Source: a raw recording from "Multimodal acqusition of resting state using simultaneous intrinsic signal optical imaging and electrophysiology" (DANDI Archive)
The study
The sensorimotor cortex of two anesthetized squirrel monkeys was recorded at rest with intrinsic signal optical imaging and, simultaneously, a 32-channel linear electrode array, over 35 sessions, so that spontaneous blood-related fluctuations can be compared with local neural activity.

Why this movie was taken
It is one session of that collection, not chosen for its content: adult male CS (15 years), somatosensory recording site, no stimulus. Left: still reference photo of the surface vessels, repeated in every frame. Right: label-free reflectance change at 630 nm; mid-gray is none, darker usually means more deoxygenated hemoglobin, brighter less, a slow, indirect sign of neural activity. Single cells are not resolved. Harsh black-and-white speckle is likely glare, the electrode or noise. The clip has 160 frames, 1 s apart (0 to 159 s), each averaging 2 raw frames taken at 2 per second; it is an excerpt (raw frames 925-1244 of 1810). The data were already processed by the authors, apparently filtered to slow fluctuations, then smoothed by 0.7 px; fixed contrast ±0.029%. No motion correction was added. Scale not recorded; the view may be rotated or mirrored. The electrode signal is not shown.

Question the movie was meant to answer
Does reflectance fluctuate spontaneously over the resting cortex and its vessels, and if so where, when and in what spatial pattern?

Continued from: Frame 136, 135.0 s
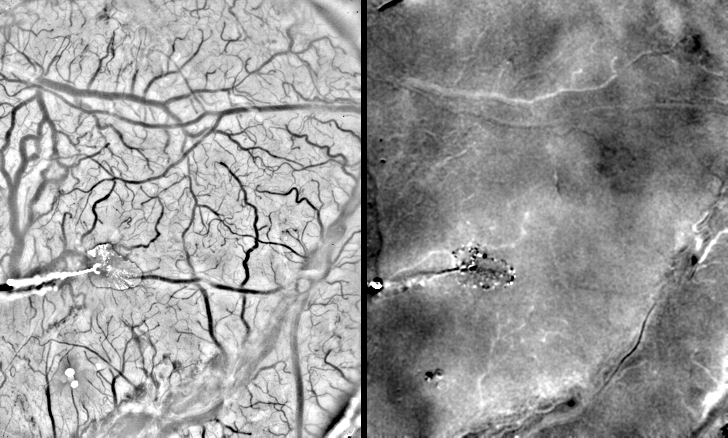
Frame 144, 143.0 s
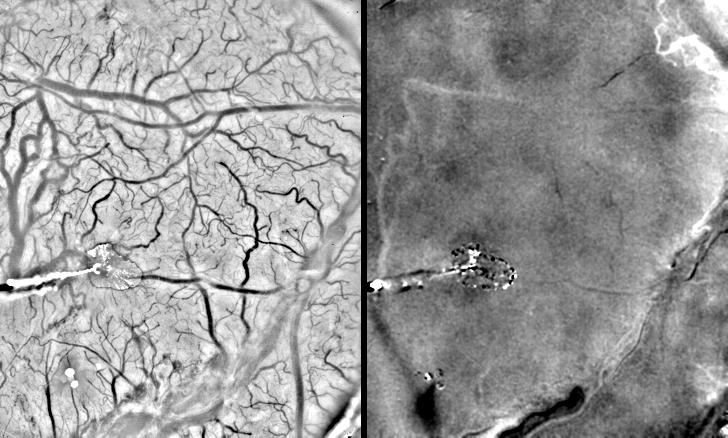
A fourth oxygenation surge is entering the cortex along the upper vessel band. A small vessel in the corner brightens at 138-139 s, and brightening along the band strengthens and spreads inward by 142-143 s, while the deficit beside it shrinks. The surge arrives only about 30 s after the third, which further weakens the 50 s rhythm. Supply is probably overtaking use, although the harshest corner signal may include surface motion.

The thin branch now supports drainage more clearly. Brightness fades from its outer end by 139-140 s, darkness replaces it there, and by 142-143 s only the trunk's thick end stays bright, while the vessel descending from it brightens. Better-oxygenated blood is probably passing downstream.

The deficit focus beneath the branch clears by 139 s, and the very dark neighbouring vein then darkens faintly by 142-143 s, as late washout predicts. The small vein below its tip brightens at 138-140 s, then loses that signal as surrounding cortex returns toward neutral.

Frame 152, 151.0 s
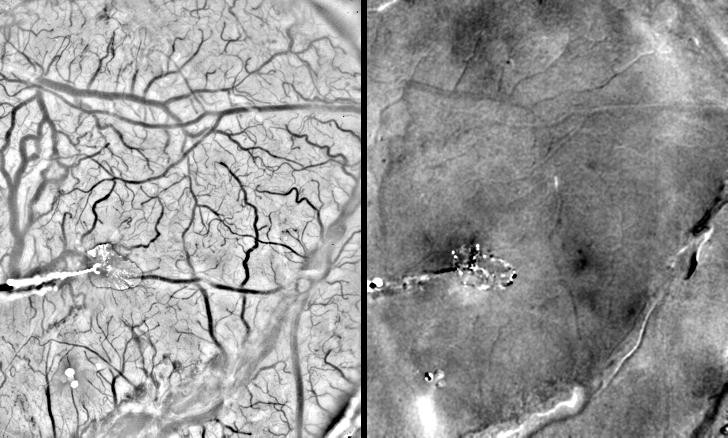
The cortex between the small vein and the large band falls into a new oxygenation deficit, and the small vein darkens in sequence. Darkness lies at its upper tip at 143-144 s, runs along the vein by 146 s and reaches the band by 147-148 s. Tissue on its outer side darkens over the same seconds, with one compact focus from 146 s and another near the band by 150 s, while the electrode side stays paler. That sharp edge suggests the vein borders separate supply territories. The vein's upper part then pales before most of its lower reach, as washout by downstream drainage predicts. The very dark neighbouring vein becomes faintly bright inside the deficit, perhaps carrying earlier, better-oxygenated blood.

The fourth surge is brief: the band largely loses it by 148-149 s, while the corner, brightest at 145 s, is only fading at 150-151 s, so oxygen use probably overtakes supply again, first along the band. Near the trunk, its thick part and short branches turn dark while the nearest tissue deficit retreats, repeating the venous delay.

The tip flips bright around 149-150 s, uniformly across its width, which points to a real blood or diameter change there; local movement may still affect the band's edges.

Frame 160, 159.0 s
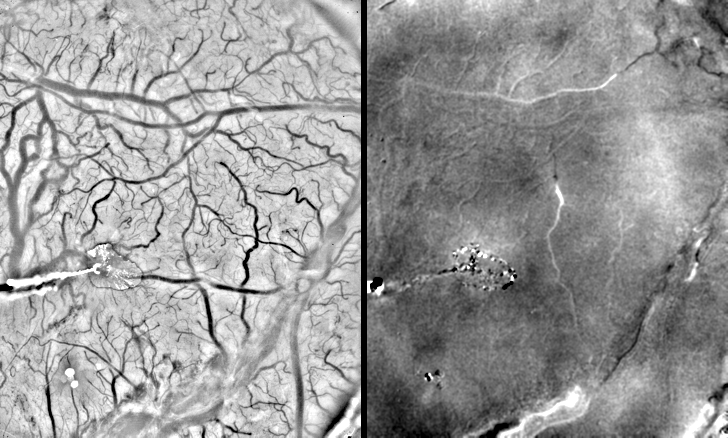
The small vein is again carrying better-oxygenated blood toward the large band. Brightness grows from its upper tip at 151-154 s, passes midway by 156 s and nears the band by 158-159 s. The compact deficit foci beside it have mostly cleared by then, but surrounding tissue stays only near neutral, so the blood probably enters near the tip, where small side branches join. Brightness also spills from the tip past the junction that bounded it, so this boundary does not always hold. The line above the tip turns dark at 158-159 s, again fitting a flow divide, though a conducted diameter change remains possible.

Cortex inward of the upper band brightens from 155 s, and the very dark neighbouring vein becomes faintly bright within it. The thin branch brightens strongly on its trunk side and the trunk follows within about 2 s, while its outer stretch and the corner vessels darken, again split at the hooked branch's junction. Supply is therefore still shifting between regions without any stimulus, with veins redistributing its effects. The large band's edge reversal at 158 s may be motion, and neural origin remains untested.

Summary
The resting cortex keeps shifting the balance between oxygen use and blood supply, region by region, and draining vessels appear to redistribute the results. Brightening at 630 nm suggests less deoxyhemoglobin, and darkening suggests more, always relative to a view whose average is held near zero. Cortex along the upper vessel band gains oxygenated blood near 8-12, 61-67, 111 and 141-145 s. A strong deficit at 32-39 s follows the first gain, and others appear around 97 and 131 s. Cortex beside the lower band has its own deep deficits at 42-43 and 118 s. Cortex on either side of the small vein exchanges states between 70 and 92 s, but both sides darken by 98 s, so strict alternation fails. A surplus under the thin branch at 119 s becomes a deep deficit by 130-132 s, then recovers.

Vessel signals are ordered. Over the whole record, the small vein's signal reaches its lower stretches about 2-3 s after its upper part, and the lower part lags its own tissue by about 3 s. The thin branch leads the trunk's thick end by about 2-3 s, though less consistently. Both fit venous drainage. The very dark neighbouring vein shows no consistent delay after its tissue, and the trunk's brightening before most tissue above it at 83-86 s shows that delay alone is insufficient. Arteriolar tone probably sets local supply, but neither it nor neural activity is measured here.

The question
Partly. Reflectance clearly fluctuates without a stimulus, in both parenchyma and vessels, over seconds to tens of seconds. The pattern is regional: broad patches, some with edges along vessels, often change in opposite directions (0, 92 and 119 s), while 39 s shows a strong deficit mainly in the upper corner. Some of that opposition is built in: the average of the view barely moves here or in the other recordings checked, so any brain-wide swing was probably removed, and such removal can create false opposition (PMC4923135). Vessels have their own patterns: the trunk and its branches are bright at 92 s and dark at 119 s, and the small vein stands out at 159 s. Surge intervals of about 50, 50 and 30 s do not establish a rhythm, and less than 1% of the fluctuation power is faster than 0.1 Hz, so faster vasomotion cannot be judged. A small whole-surface shift, largest near 23, 36 and 118 s, adds paired edges to the trunk but explains little of the parenchymal or small-vein signals; local movement may still affect the large band. Neural origin cannot be judged without the electrode signal.

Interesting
1. The small vein passes its changes toward the large band, although single episodes vary: at 24-28 s only its upper stretch leads. A short tip between two side-branch junctions often has opposite polarity to the vein below. Confluence of different blood or a flow divide could cause this; movement explains almost none of it. Confidence in the overall delay is fairly high, in the cause low to moderate. Laser speckle or tracked red cells would show flow direction.

2. The thin branch holds opposite signals on either side of one boundary and swaps them (119-127 s); the split returns at 159 s. The boundary sits where a hooked side branch joins, so a confluence or a flow divide at that junction is likelier than a random diameter change. The split is clear, its cause uncertain. Two-photon imaging of diameter and flow would distinguish these.

3. Fine vessels edge some tissue territories, notably beside the small vein at 143-151 s. Neighbouring capillary beds may have separate supplies. Confidence is moderate. Unsubtracted multiwavelength imaging, arterial mapping and correlation with local electrode activity could separate supply boundaries from neural ones.

